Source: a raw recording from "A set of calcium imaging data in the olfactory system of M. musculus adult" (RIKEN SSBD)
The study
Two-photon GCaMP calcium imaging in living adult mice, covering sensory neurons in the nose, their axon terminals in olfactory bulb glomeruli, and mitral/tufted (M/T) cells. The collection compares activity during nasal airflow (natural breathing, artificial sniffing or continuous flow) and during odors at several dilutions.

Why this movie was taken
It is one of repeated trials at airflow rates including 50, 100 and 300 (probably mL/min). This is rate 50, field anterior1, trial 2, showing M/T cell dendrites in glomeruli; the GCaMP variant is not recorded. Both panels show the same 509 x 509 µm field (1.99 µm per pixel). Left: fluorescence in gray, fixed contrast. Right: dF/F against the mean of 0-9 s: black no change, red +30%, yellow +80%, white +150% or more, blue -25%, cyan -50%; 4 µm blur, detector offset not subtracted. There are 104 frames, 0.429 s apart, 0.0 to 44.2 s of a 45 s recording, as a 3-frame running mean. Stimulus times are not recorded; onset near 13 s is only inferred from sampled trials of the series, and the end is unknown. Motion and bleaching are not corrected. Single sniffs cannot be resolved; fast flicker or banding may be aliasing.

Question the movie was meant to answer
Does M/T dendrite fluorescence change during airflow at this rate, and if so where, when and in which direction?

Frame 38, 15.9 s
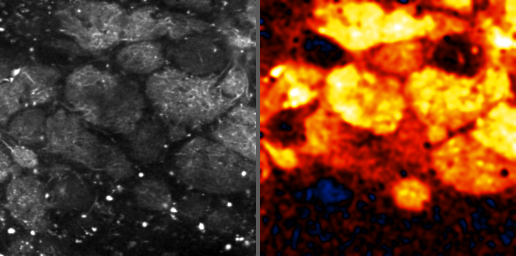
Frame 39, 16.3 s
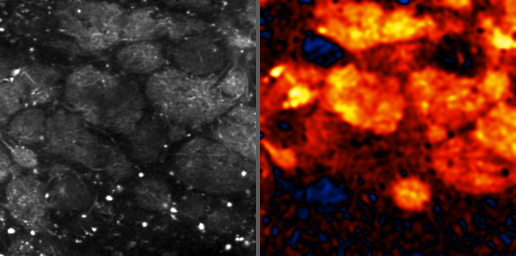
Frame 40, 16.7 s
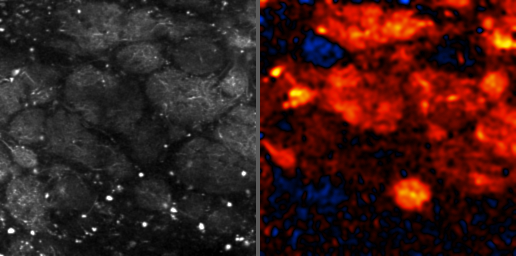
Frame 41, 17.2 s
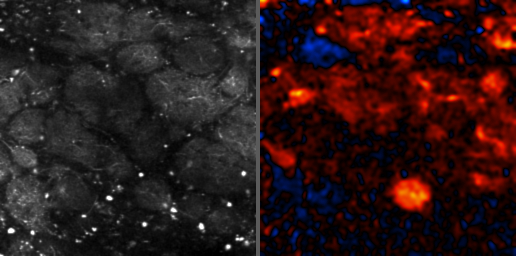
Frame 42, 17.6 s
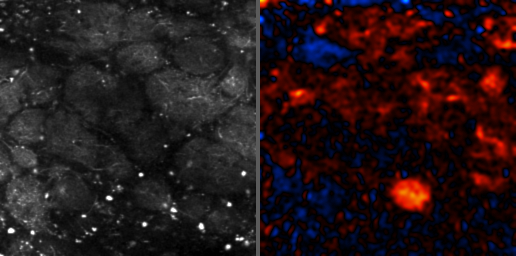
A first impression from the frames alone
Shared collapse of excitation about 2-3 s after onset, long before the inferred end of airflow. Seen: tufts near their peaks at 15.0 s lose much of their signal by 15.9-16.3 s. The large central and right-side glomeruli roughly halve between 15.9 and 16.3 s, and most are nearly empty by 17.6 s. The 3-frame mean can only blur this fall, so the true drop may be steeper. The notes place the collapse at rates 100 and 300 near 23.6-24.9 s. Inference: at this low rate the network behaves as an onset detector. Receptor adaptation, recruited inhibition, a brief pressure overshoot when the valve opens, or flow settling below a mechanical threshold could each do this. A collapse shared by channels with different peaks favours a common change in drive or a global inhibitory signal over independent adaptation.

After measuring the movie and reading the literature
Airflow burst fades early at low flow rates
When air is sent through a mouse's nose, most responding olfactory bulb tufts give a burst that fades within about three seconds in all four low-flow trials, and does so at the same time at twice the flow with a small remainder, so the early fade is not special to the lowest rate; its cause is untested.

What cannot be tested comes first: there is no pressure, valve or sensory-axon record, rates 100 and 300 were seen in one movie each, and everything comes from one field. The cause of the early fall is therefore inference.

The fall itself is seen clearly. In this rate-50 trial, 9 of 11 strongly responding tufts are below 10% of peak by 17.6 s; 8 of 11 meet this in all four rate-50 trials. Two, a lower spot and a small right glomerulus, persist. Median half-fall is 15.75 s here and 15.76-15.77 s in the other three trials. A three-frame mean can only blur such a fall; undoing it leaves a two-second decline. Drift and saturation are negligible.

The idea of a low-rate onset detector is weaker. The single rate-100 trial falls at the same time (15.78 s), leaving a plateau of about 8% of peak that ends near 23.9 s. At 300 the early fall is partial, onto about a third of peak, also ending near 23.9 s. The sustained part is steeply graded, about 0.01, 0.21 and 0.92 dF/F, whereas the burst changes much less: peaks at 100 are within 10% of rate 50 in 9 of 11 strong tufts.

Several measurements limit this. Only 5 of 11 tufts at 100 lie inside the rate-50 range. At 300 the burst exceeds that range in 9 of 11 (ratios 0.95-1.28) and is 1.2-1.6 times larger in three weaker tufts, from the first frames. The early rise at 100 is slightly lower than at 50, and onset at 100 and 300 is 10-20 ms later. Small differences in field position or focus may contribute.

Two accounts remain close. A start-up transient of air delivery followed by weak steady flow is my best guess (45%). Such spikes are a recognised hazard: a bee airflow study diverted closed-valve air to avoid one, and a mouse odor study tuned its lines against pressure shock. An adapting sensory response already near its onset maximum at 50 is almost as likely (38%) and fits the larger burst at 300 better. Global inhibition as the main cause is unlikely (6%), because 300 keeps strong activity and fall times differ reproducibly between places.

Air probably stays on at 50: one left-edge glomerulus steps up at 24.0-24.9 s in 4 of 4 trials, above its controls.

The nearest opened paper, PMC3027679, reports air-sensitive mitral cells in rats but no burst compared across rates in the passages read. The likely source was unreadable and probably plots these data as Figure 1E.

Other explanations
1. Phasic, adapting sensory drive that is already near its onset maximum at 50, with a tonic part that grows with rate: about 38%. For: fits all data, and the larger burst at 300, most of all in weak tufts, fits it more easily than a fixed puff. Against: 50 and 100 have similar peaks even in weak pixels (0.85 in the 0.2-0.6 dF/F bin). Not excluded.
2. First air clears odor or vapour held in nose or tubing: about 8%. For: a fixed dose would be rate-independent. Against: slower flow should stretch it, but 50 and 100 share their half-fall time. Not tested.
3. Recruited global inhibition (onset detector) as the main cause: about 6%. For: a few tufts dip below baseline (about -0.2 in an upper-left one). Against: at 300 an equal or larger burst leaves about a third of peak; half-fall times differ stably among places (trial-to-trial r 0.88-0.91 at rate 50), so it is not one synchronous shut-off. Inhibition as a contributor is untested.
4. Air stopped near 15.5 s only at 50, or another cause: about 3%. Against: the same fall at 100, where a plateau lasts to 23.9 s; the late step at 24-25 s at 50.
5. Motion, bleaching, display or averaging artefact: excluded for the fall itself. A focal difference between trials is not excluded for individual tuft ratios: baseline images at 100 and 300 are shifted 1-2 px and correlate only 0.74 and 0.83 with the main movie.

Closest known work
Nearest opened: PMC3027679 (passages): rat, deodorized nasal airflow at 200-800 ml/min, 12 of 45 mitral cells air-sensitive. Same: nasal air without added odor changes M/T activity. Differs: electrophysiology, and no onset burst compared across rates in the passages read.
PMC8691435 (passages opened): honey bee antennal lobe, glomerular imaging of clean-air pulses at two speeds; responses called tonic, and a cited moth study reports fast decay. It diverts closed-valve air to prevent pressure build-up and an initial spike. Differs: insect, spike removed.
PMC12506969 (passages opened): mice discriminate airflow rates; bulb interneuron imaging; cites Iwata 2017 for oscillation phase unchanged across rates. Differs: no M/T onset kinetics.
PMC7378796 (passages opened): sniff-locked M/T GCaMP signals. Differs: no flow steps.
PMC4672005 (passages opened): M/T odor responses adapt; line impedances tuned to minimise pressure shock. Differs: odor, spikes.
PMC4585128 (search summary only): M/T glomerular habituation after 30 s odor. Differs: odor, slower.
PMC6596515 and PMC4299258: not in the open collection.
Left as new, if the source does not already plot it: the comparison of early burst and late plateau across rates in one field. Phasic-then-tonic responses to a stimulus step are ordinary.

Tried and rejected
Fully rate-independent burst (my first draft): rejected; at 300 it exceeds the rate-50 range in 9 of 11 strong tufts and is 1.2-1.6 times larger in three weaker ones. Low-rate specificity: rejected for rate 100, same half-fall. Single synchronous shut-off: rejected. Averaging hiding an instant drop: rejected, still 2 s after deconvolution. Saturation as the reason that 50 and 100 match: unlikely, as weak pixels match within 15%; at 300 saturation is not excluded. Controls: step-map reproducibility is near zero (-0.04 to 0.07) in baseline and after about 34 s. Ten literature searches used; an extra one was refused. Cannot be run: nasal pressure, valve signal, axon imaging, more trials at 100 and 300.

